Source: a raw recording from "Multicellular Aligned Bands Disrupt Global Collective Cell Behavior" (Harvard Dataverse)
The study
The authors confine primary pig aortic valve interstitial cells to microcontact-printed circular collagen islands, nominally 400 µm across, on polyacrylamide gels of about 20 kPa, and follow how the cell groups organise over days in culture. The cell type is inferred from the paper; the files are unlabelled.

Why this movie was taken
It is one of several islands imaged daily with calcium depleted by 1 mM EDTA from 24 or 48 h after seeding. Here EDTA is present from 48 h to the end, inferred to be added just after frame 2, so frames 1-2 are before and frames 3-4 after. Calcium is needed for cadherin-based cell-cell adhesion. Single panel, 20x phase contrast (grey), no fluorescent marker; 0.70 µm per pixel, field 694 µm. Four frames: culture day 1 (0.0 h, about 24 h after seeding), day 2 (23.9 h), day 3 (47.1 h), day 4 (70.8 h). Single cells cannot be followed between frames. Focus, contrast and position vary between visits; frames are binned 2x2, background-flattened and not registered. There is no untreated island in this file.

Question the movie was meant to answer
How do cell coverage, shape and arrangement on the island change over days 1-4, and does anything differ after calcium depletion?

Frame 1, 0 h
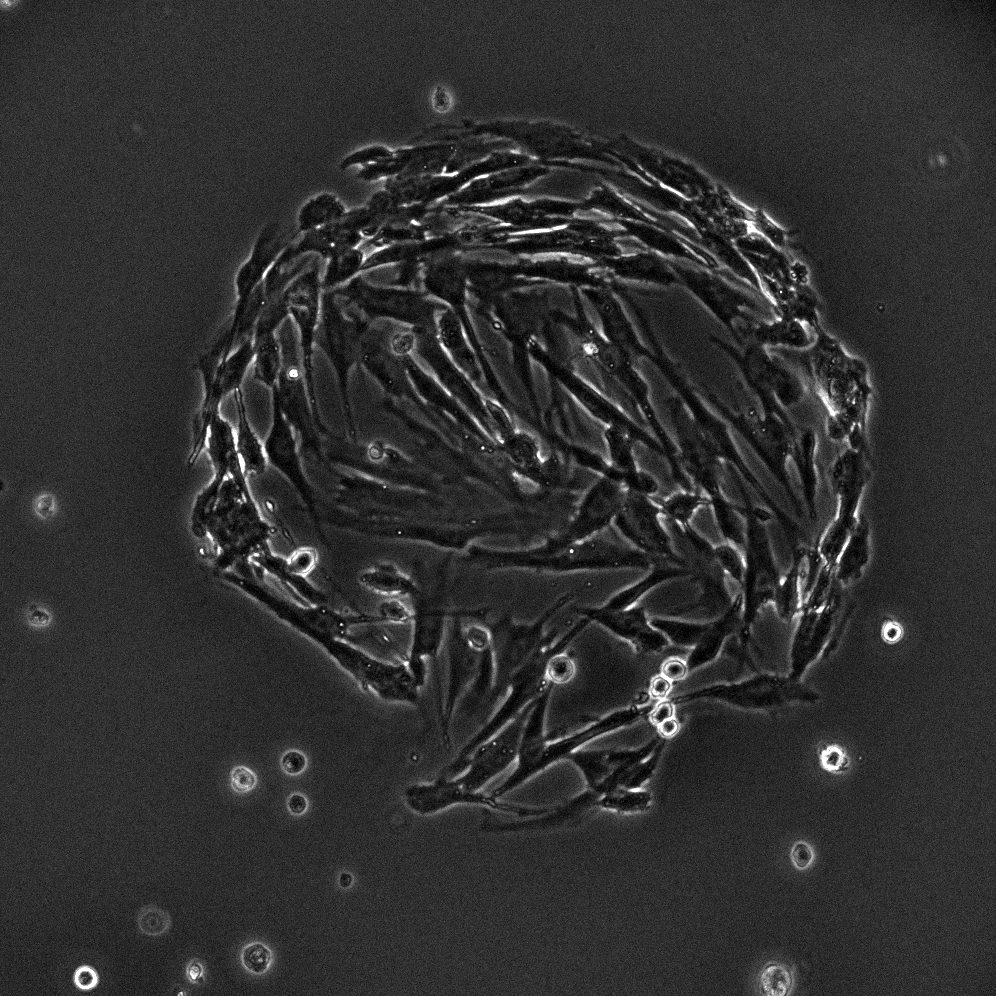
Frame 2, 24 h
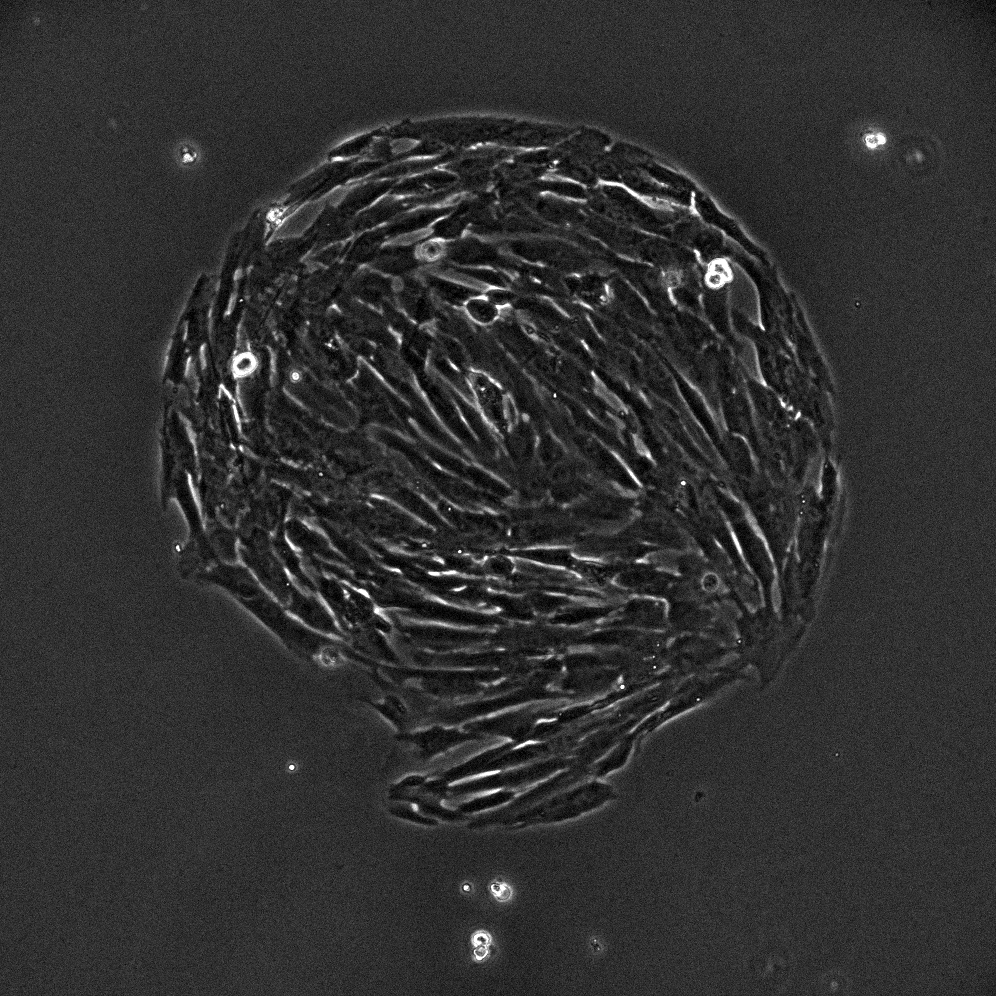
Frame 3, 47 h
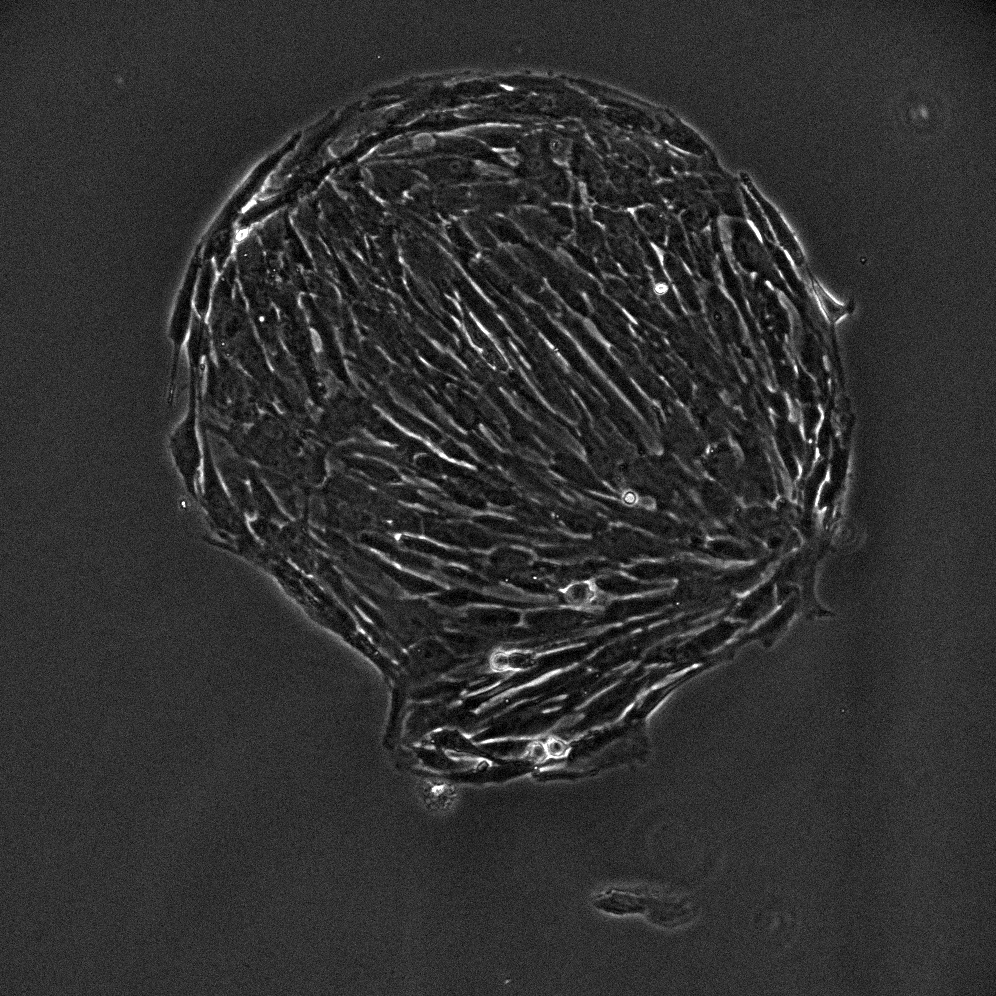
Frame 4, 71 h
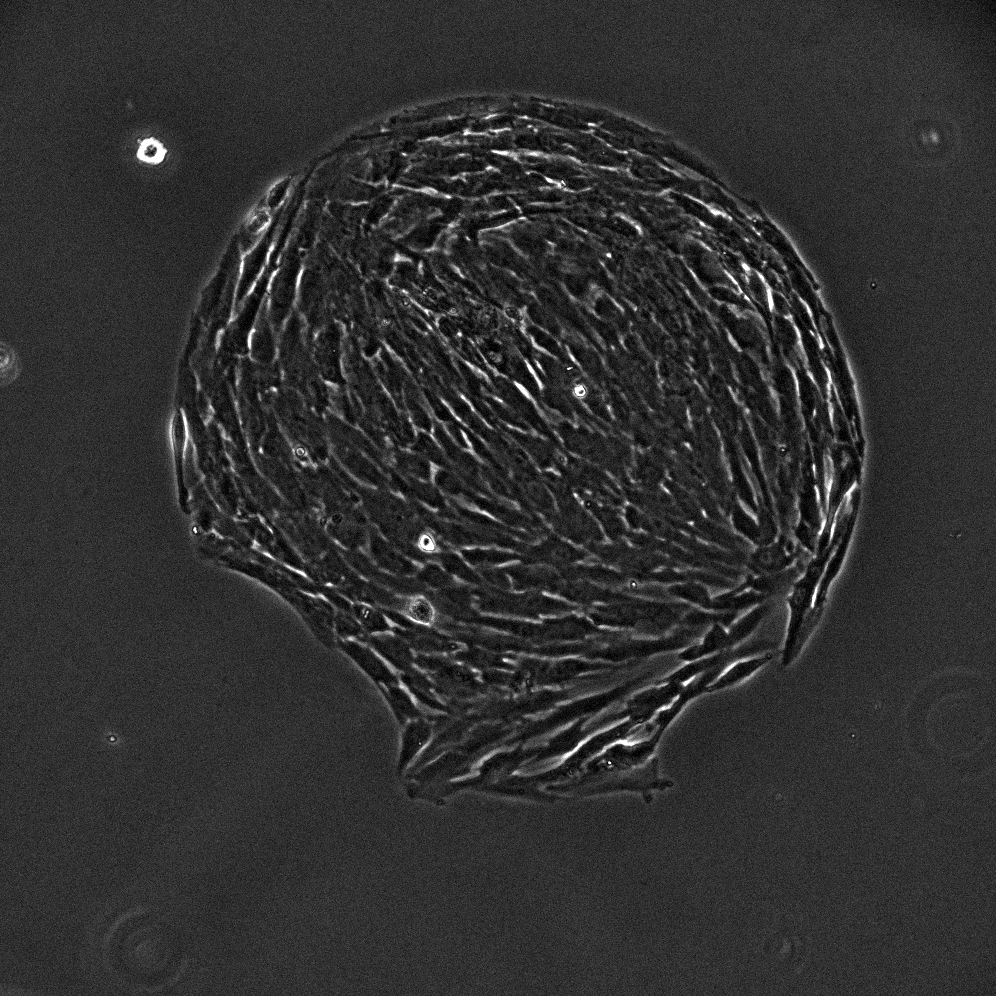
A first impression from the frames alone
The convergence of valve cells sits at a fixed corner of the adhesive outline, so the print may place the orientation defect. From 24 h, oblique interior cells, crosswise cells and lobe cells all fan into one marginal site. On days 1, 2 and 4 a tapered cell tip ends at about the same corner relative to the island, within the limits of unregistered frames. The day-1 tip precedes the convergence, while most of the lower interior was still bare or disordered. The notes compare the site with a spontaneous defect of spindle cells in a disc. A corner that pins cells and gathers their long axes is a simpler alternative and would explain why the site stays put through EDTA. The opposite corner, at the other notch, shows no comparable fan: cells there run smoothly along the edge. A corner is therefore not sufficient, and the interior axis, which points at the convergent corner, may select which corner becomes the focus. The convergence and approximate corner match are seen; pinning and selection are inference.

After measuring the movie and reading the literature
Valve cells converge near, not at, a corner
Spindle-shaped valve cells on one misshapen round patch fan into a spot near a corner, but two whole round patches show similar fans at the rim, so a corner is not needed to explain it, though a weak influence cannot be ruled out.

The decisive test, prints with deliberate corners at several places, cannot be run: one island is notched, no collagen label or untreated island is available, and local winding could not be measured at the edge. What follows bears on whether a corner is needed, not on whether it has any effect.

Valve interstitial cells are spindle-shaped and lie along the edge of a round adhesive island. If the interior lines up along one direction, the two arrangements clash at the ends of that diameter. The question was whether the fan of cells at the lower right is such a clash or is placed by a corner of the notched outline.

The fan is seen on 3 of 4 days: the site scores 0.74-0.80 from day 2 against a rim median of 0.30, but on day 1 (0.55) it is no stronger than other sites. The same scan finds both poles of a synthetic two-defect disc. The opposite notch corner is not a focus in any of 4 frames. A tapered tip ends near the same place on 3 of 4 days.

Whether it is fixed at the corner depends on the measure. On day 2 the local focus lies almost on the corner, which favours the first reader. On days 3 and 4 it sits about 35 um further up the rim, roughly twice the error. A whole-island fit with two half-integer defects and no corner puts the pole at -24 to -28 degrees on all days, and the corner at -41 is outside the bootstrap range in 4 of 4 frames. Leaving out the notched lower part still yields -27 to -30 degrees, with wider ranges. The first reader missed a partner focus on smooth rim at the upper left.

Two complete islands out of five opened, ROI11 and ROI13, show paired rim foci in 8 of 8 frames, persisting in EDTA. So a corner is unnecessary for such a fan or its persistence. Against a general rule, ROI17 lacks stable poles (1 of 4 frames) yet fits the model at 0.71-0.78, so the fit alone is not strong proof.

These are single-plane phase-contrast frames, binned and flattened but not averaged or projected; that processing would not create a fan visible by eye. Daily sampling hides how it formed, and registration error limits the shift.

Cause is inferred. Two half-integer defects in discs of spindle cells are established (Duclos 2017, as reviewed in PMC8767198). The source paper could not be read. What is left as new is one more example in valve cells; corner pinning is unsupported, and a weak corner bias stays open.

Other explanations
1. The corner creates or pins the defect (about 7%). For: day-2 local focus within about 30 um of the corner, day-1 and day-2 local peaks at -40 and -35 deg. Against: days 3-4 at -25 deg; global fit excludes -41 in 4 of 4 frames; partner focus has no corner; foci form in 2 complete islands; the other corner has none.
2. The corner weakly biases an axis that forms anyway (about 15%). For: the axis ends 13-17 deg from the corner, the pair is off-diameter, and bootstrap ranges without the lower part reach -38 deg. Against: nothing decisive; one island, so chance is a full alternative.
3. Registration or segmentation artefact (under 2%). Against: the fan is visible in native frames.
4. The notches are bare collagen rather than missing print. The lobe's lower edge lies near the circle fitted to the upper rim; the stable outline over four days favours missing adhesive. No collagen image, so untested.
5. EDTA moved the focus between days 2 and 3. Timing fits, but the global fit does not move and there is no untreated island: cannot tell.

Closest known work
Nearest: PMC8767198 (opened, selected passages). It reviews Duclos et al. 2017 (not opened): only two +1/2 defects in discs of spindle cells, energy minimum at 0.669 R; it extends the theory to smooth non-circular shapes and leaves corner singularities to future work. Same: two near-rim defects, edge-tangent cells. Different: theory; no valve cells, EDTA or notch. Left as new: only the example in valve cells with EDTA on a notched island.
PMC8478414 (opened, selected passages): fibroblasts in circular patterns; EGTA at 24 h left boundary cells more circumferential at 48 h. Different: cell line, rigid substrate, radial alignment, no corner focus.
PMC5789434 (opened by keyword; abstract): liquid-crystal theory of geometry-positioned defects. Different: not cells.

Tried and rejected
First segmentation failed (mask filled the frame); redone in a check. Local winding loops gave -1 to +1 depending on radius, because about half of each loop lay outside the cells; not used, so the defect charge is inferred from the global fit. The first two-defect fit returned no output; rerun coarser. The two-defect fit score alone is not selective (ROI17 0.71-0.78), and peak separation of at least 150 deg alone is not specific (3 of 7 frames in gapped islands). Searches for cells in polygonal or notched patterns returned no relevant cell study.

